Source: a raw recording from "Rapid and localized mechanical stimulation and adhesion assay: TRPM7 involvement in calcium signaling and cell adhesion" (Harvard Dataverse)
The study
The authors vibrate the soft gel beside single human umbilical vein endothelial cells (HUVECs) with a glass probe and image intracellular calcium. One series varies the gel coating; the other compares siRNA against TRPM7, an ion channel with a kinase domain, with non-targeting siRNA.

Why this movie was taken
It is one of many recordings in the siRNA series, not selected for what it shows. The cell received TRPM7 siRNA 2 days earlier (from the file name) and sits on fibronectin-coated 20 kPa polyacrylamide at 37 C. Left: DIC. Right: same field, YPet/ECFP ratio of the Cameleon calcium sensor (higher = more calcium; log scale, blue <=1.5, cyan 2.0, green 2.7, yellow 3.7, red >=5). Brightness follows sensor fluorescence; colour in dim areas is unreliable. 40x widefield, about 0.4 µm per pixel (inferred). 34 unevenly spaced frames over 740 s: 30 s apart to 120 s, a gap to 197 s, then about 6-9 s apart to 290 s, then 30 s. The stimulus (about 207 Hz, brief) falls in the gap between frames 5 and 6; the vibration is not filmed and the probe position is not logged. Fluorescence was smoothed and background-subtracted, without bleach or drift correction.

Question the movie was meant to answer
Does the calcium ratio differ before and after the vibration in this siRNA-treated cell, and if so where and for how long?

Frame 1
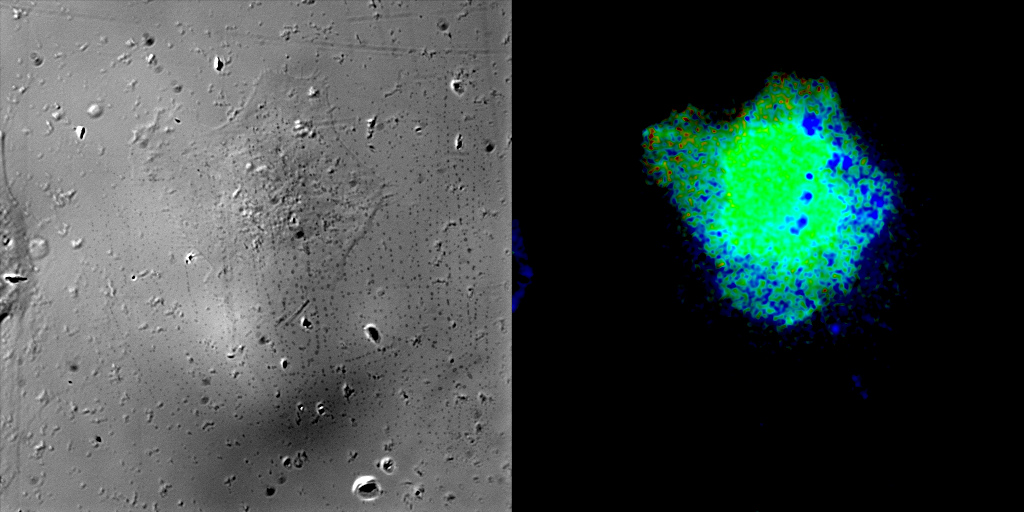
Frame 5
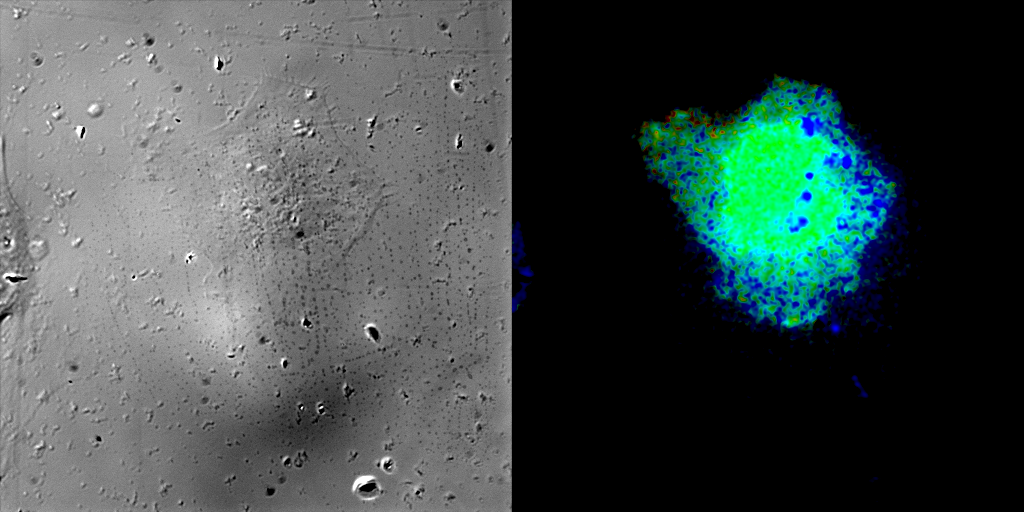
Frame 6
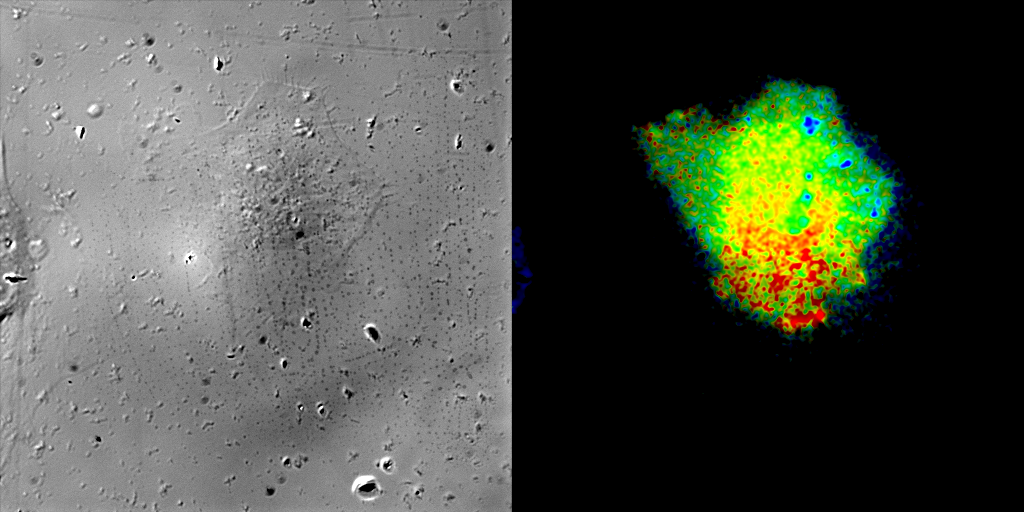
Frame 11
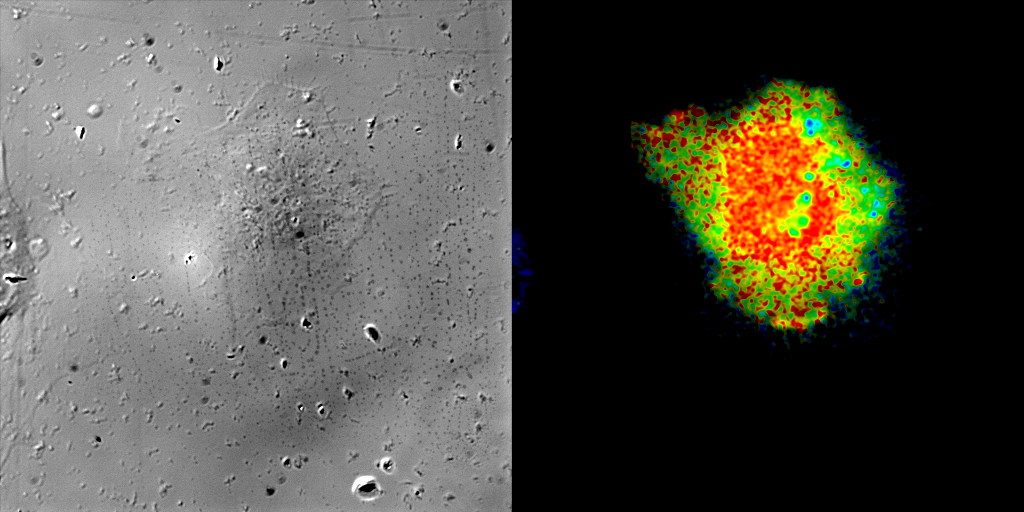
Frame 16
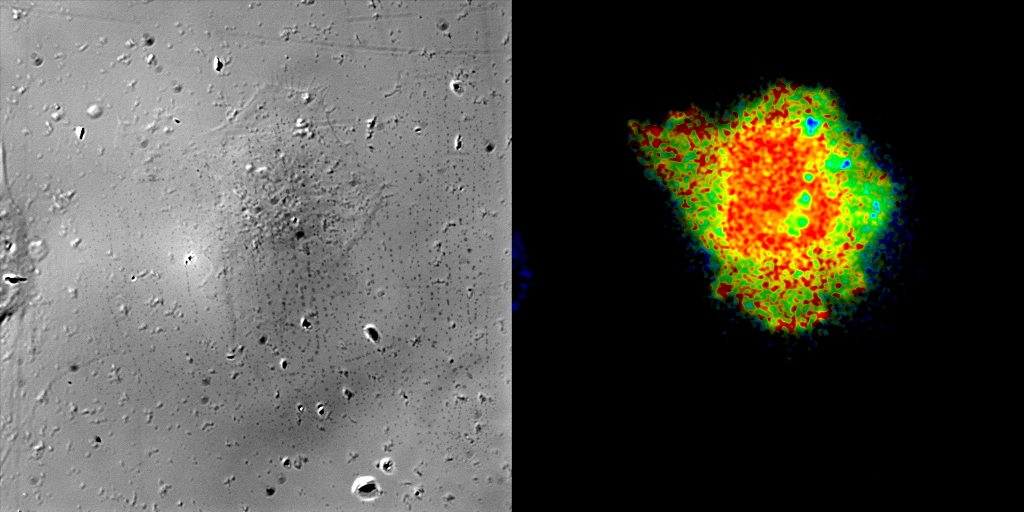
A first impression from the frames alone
DIC shading beside the rounded lamella changes across the stimulus gap and may be the shadow of the out-of-focus probe. Seen: in frames 1-5 DIC has a strong, broad bright-to-dark shading whose dark lobe lies just beyond the tip of the rounded lamella. From frame 6 on, the bright part has moved and the dark lobe is much weaker, and it stays so to the end. Small gel marks keep their places, so the field did not simply shift. Inference: a glass probe held above focus would cast such a shadow, and moving or lifting it after the stimulus would change it. That would independently place the probe near the rounded lamella, the region with the highest first calcium reading, and so support local force transduction as the origin. A change in focus, condenser or meniscus shading is the main alternative.

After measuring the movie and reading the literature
Background shading shift is optical, maybe the probe
The grey shading below the cell really does change in one step while filming was paused to apply the stimulus, but all six recordings show some such step and only two of the six have a patch that would fit a raised glass probe, so it cannot show where the cell was pushed.

What cannot be tested comes first. There is no probe-free recording, the probe is never visible, and its position is not logged, so the cause of the shading is inference. The proposed comparison of shading side with calcium side cannot discriminate, because the lab's earlier paper puts the probe below the cell in camera images and all three focal calcium starts in the six recordings are also below.

The cell itself responded to a nearby gel vibration with a rise that began at its lower end: in the first frame after the pause the lower third had risen 0.59 log units and the upper third 0.23; the upper third reached 0.50 within about 40 s.

The shading change is real. It is one step between frames 5 and 6, more than thirty times any other frame-to-frame change in this movie. Local features stay within about 0.2 px and fine contrast is unchanged, so it is neither stage drift nor a large refocus. It is visible in single raw frames and clipping is negligible, so averaging did not create it. Across the recordings, 6 of 6 stimulus pauses have such a step, against 4 of 157 other pairs, all from two one-frame excursions.

The broad bright/dark pair that disappears here lies about 56 px, or 22 um at an inferred pixel size, outside the cell edge, near the 23.5 um predicted by the published probe geometry. The same-day control-siRNA recording gives 58 px. A parked, out-of-focus probe is plausible.

Several results count against it. The Methods say the probe was placed after imaging paused, yet the stronger structure is present before. Only 2 of 6 recordings have this geometry; four have broad patterns, as expected when arm, lid or medium surface is disturbed. All six steps fit a dipole with R2 0.75-0.93, so the good fit is not specific. The second case is oriented about 60 degrees from its shear estimate, moved in one log fit, and its cell rose equally in both thirds. A synthetic control shows the fit works on quiet frames (4 of 4) but fails on broad steps (0 of 4), so those siblings neither support nor refute a probe image. Shading also changed briefly in two recordings without a logged stimulus.

The biology hoped for, calcium starting near the probe, is already stated in the source paper and the 2011 paper from the lab. The shading adds no independent evidence of local force transduction and, as it occurs in 4 of 4 TRPM7 and 2 of 2 control-siRNA recordings, says nothing about TRPM7. Verdict: observation confirmed, interpretation undecided; an optical side effect coinciding with the stimulation pause.

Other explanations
1. General disturbance of illumination, condenser, lid or medium surface when arm and chamber are handled. For: 6 of 6 step at the gap, 4 of 6 with field-wide patterns (planar R2 0.51-0.65; mean up to +60 grey levels); one-frame excursions in 2 of 6 recordings, unlogged and without a calcium jump, show that shading can change without stimulation. Against for the main movie: compact, planar R2 only 0.19. About 0.5.
2. Lasting gel dent. For: persistent. Against: the stronger structure precedes contact and features do not move. About 0.05.
3. Focus change. Against: fine contrast and registration unchanged. About 0.05.
4. Fixed pattern, drift, clipping or processing. The fixed pattern is real and probably explains the faint dark band that remains, but not a step. About 0.04.
5. Cell shape change. Too narrow for a shading about 150 px wide. About 0.01.

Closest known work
PMC4422584 (opened, parts): same experiment; probe location in DIC for a typical cell and local calcium rise near it. PMC3203865 (opened, parts): nearest earlier paper, same lab; probe below the cell in camera images, near/middle/far thirds, local and global responses; differs in probe (about 50 um, 13 um away, lateral, inserted 25 um). What is left as new is only an untested suggestion that DIC background might recover the unlogged probe position. PMC5472168 (BaSiC; search abstract only, not opened): generic correction of shading that varies in time.

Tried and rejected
Side matching over six cells: first-frame calcium rise clearly larger in the lower third in 3 of 6 (0.59 vs 0.23 log units; 0.50 vs 0.27; 0.13 vs 0.06), equal or nearly so in 2 (0.19 vs 0.19; 0.10 vs 0.08), absent in 1 (0.00 vs 0.01). All focal starts are below, so any pairing matches.
Dipole fit as a probe detector: synthetic dipoles injected into quiet frame pairs of two siblings were recovered within 2 px, 4 of 4; injected on top of their gap steps, 0 of 4 came back within 25 px. So failure to find a compact pair in recordings with broad steps is not evidence of absence. Fits of differences in quiet pairs have amplitude 0.4-2.3 grey levels, against 38 here, but R2 up to 0.72, so R2 is not a criterion.
Fits for the broad-step siblings were also unstable between runs (TRPM7-D1-C1 centre 212,291 in a check).
Flat-fielding from other movies gave no clean background. Bottom-edge fluorescence glow fades over frames rather than stepping. Shear estimates unstable in other4 and other6. Searches in checks found no paper on locating a probe from DIC background.

